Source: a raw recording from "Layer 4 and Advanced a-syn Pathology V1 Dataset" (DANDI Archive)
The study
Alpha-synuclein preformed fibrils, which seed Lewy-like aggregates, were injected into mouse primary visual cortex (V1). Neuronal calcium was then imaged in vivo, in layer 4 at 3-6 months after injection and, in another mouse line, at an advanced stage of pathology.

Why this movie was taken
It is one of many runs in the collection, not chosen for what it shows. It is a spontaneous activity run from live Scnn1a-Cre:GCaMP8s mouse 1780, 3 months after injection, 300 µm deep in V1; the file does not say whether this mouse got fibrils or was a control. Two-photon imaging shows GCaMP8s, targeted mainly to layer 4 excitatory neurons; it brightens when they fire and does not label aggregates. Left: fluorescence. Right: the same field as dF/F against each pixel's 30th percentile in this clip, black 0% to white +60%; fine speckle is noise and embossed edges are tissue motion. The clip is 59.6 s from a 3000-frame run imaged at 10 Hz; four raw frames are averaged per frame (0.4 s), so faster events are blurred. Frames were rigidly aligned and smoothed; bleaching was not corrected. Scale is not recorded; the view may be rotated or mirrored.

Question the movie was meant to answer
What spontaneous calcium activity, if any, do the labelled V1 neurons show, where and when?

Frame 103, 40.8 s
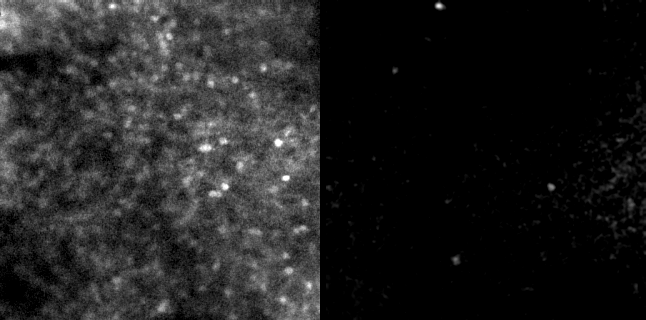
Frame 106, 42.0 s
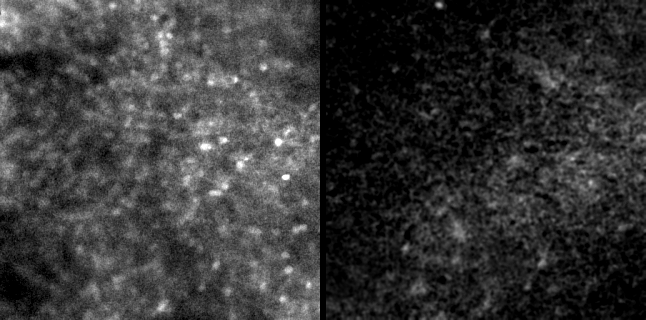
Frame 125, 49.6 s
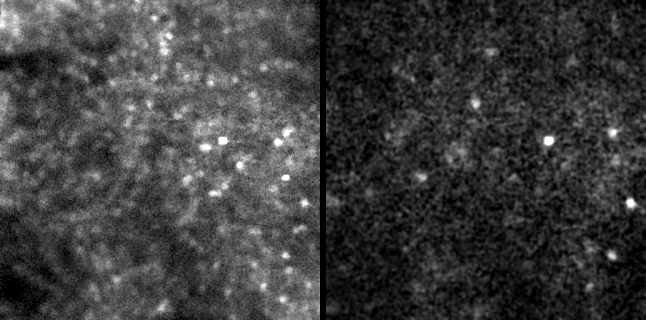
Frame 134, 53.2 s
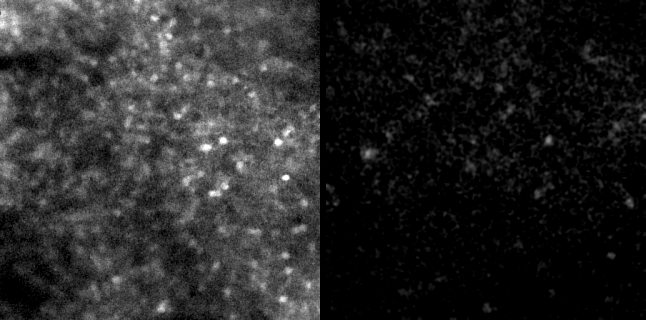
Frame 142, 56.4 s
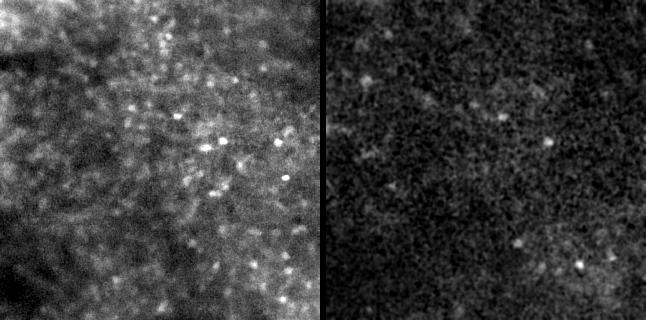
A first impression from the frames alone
Beaded processes light for one 0.4 s frame while their presumed parent soma stays bright. Frames: per note 17, thin beaded processes extend from the soma at 47.2 s and are absent at 47.6 s, when the soma is a saturated compact disc. Known: back-propagating spikes can load dendrites with calcium, and thin processes clear it faster than somata. Inference: this may be a dendritic calcium event, such as a cluster of spikes or a regenerative dendritic event, at the onset of an unusually long active period. The processes are not visible during the cell's later strong phases (49.2, 49.6, 57.6 s), so this moment was either special for the cell or an imaging coincidence.

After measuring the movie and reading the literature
A neuron's branches flash at its brightest moment
In one mouse visual-cortex neuron, thin branches stand out for about 0.4 s as the cell body reaches its brightest moment, and two of the four traced branches also tend to brighten faintly with that cell at other times, which fits ordinary spread of spikes into dendrites but does not prove it.

What cannot be tested comes first. Each frame here averages four raw frames, so whether dendrite or soma led within this 0.4 s is unknown, and the rest of the run was not available. The mechanism below is inferred.

What is seen is one strong event in one cell, 1 of 16 active somata in this movie. In frame 119 thin processes stand out around a right-of-centre soma, in both panels. The right stub rises 25% and an upper process 10% above local background; rotated copies of the masks reach 12% and 7%. Two other traced processes fail their controls. Because the masks were drawn on this frame, and a search over all positions and frames reached 8.9% against 7.8% for the whole set, the amplitude alone is not decisive. The field did not move and neighbouring somata were unchanged. Averaging and smoothing could create the beaded look, but not a process four controls do not show elsewhere around the soma; rigid alignment and the 30th-percentile baseline are common to neighbouring frames that lack it (inference).

"The soma stays bright" is partly made by clipping. The unsaturated rim is highest in frame 119 itself, and never as high again.

Two of four processes are not confined to that frame. With frames 117-121 left out they follow the soma rim (r = 0.44 and 0.45, shift p = 0.008). The far part of the upper one does too, which argues against somatic blur. Single recurrences are weak: 5 of 10 other onsets for the right stub, 1 of 10 for the upper process. Other somata also correlate with the masks, up to 0.36; after removing four of them this soma keeps 0.36-0.41. Parentage is therefore likely, not proved.

The simplest account is spike-linked calcium in proximal dendrites, crossing the noise at the cell's largest and steepest onset. That is known: in V1 layer 5, small somatic events are lost in dendrites and large ones are not (PMC6974354); basal dendrites follow firing (PMC6664352). Faster dendritic clearance would fit frame 120, but the drop lies within noise of a linear prediction, so it is not shown.

Against this account, frame 119 is two to three times what a simple linear relation predicts. Selection and noise inflate that excess, and the noise-corrected upper bound covers it, so a supralinear event is neither shown nor excluded.

No convincing second case was found: 2 of 89 active somata in the other movies passed the search, both beside adjacent somata. The source record names no paper and none was found. The injection is unknown, so nothing here bears on alpha-synuclein.

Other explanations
Regenerative or supralinear dendritic event, about 12%. For: the excess above linear prediction at 119 (residual z 5.1-5.8 right, 1.9-3.2 upper segments). Against: masks drawn on that frame, noisy soma measure, upper bound of linear prediction exceeds what was seen. No dendrite-first evidence; right exceeds 2.5 MAD in frame 29, when the soma rim was low (4.7 vs median 2.7), and upper in 117 (rim 7.7), which I cannot classify.
Processes of another co-active cell, or shared neuropil, about 14%. For: other somata also correlate with the same masks (up to 0.36), lower-left and upper-left do not follow this soma. Against: this soma has the highest r and the largest partial r; removing mean field brightness leaves 0.42 and 0.43.
Motion, focus, scan tail or processing, about 3%. Against: checks.
Noise picked out by eye, about 3%. For: null search over all positions and frames reached 8.9% vs 7.8%. Against: rotated controls and held-out coupling.

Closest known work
Nearest: PMC6974354 (opened, passages), awake mouse V1 layer 5, GCaMP6s. Same: dendrites light with the soma, small somatic events fail to show in dendrites, larger ones do, soma kinetics slower. Differs: layer 5 apical trunk and tuft, many cells, faster semi-simultaneous imaging. Left as new: only a single sighting in a Scnn1a GCaMP8s field at 300 um, labelled mainly in layer 4.
PMC6664352 (opened, passages): review; somatic firing correlates with calcium in basal dendrites and proximal apical trunk, regenerative events are the alternative.
PMC5504123 (opened, passages): layer 5 basal dendrites; back-propagating spikes give proximal calcium that depends on cell type and, in L5B, on spike timing. Dye-filled cells, not in vivo layer 4.
PMC6971207 (opened, passages): Scnn1a layer 4 V1 calcium imaging of somata and presumed dendritic neuropil; one-photon, no single dendrites seen in the passages.
PMC8643497 (not opened; abstract start only): cortical networks in vivo after striatal alpha-synuclein seeding.

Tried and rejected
Whole-template correlation: next-best frames 47 (0.33), 118 (0.31), 117 (0.25), but it mixes in soma blur; replaced by masks with rotated controls. Upper-left and lower-left traces: no soma coupling, dropped. Ridge search in all movies: mainly neighbouring somata. Main frame 93, which looked like a process below another soma, ranked 7th of 150 in its own trace, r = 0.10 with its soma without that frame. Radial search hits in rec_16239285 and rec_16239090: adjacent somata. Matching rec_16239285 to this field failed (best correlation 0.10). My first draft's argument that scaling from frames 47 and 145 predicts 16-20% used only favourable frames; the 20 brightest frames predict 9.6%, so it is withdrawn. Raw 10 Hz frames are not available.

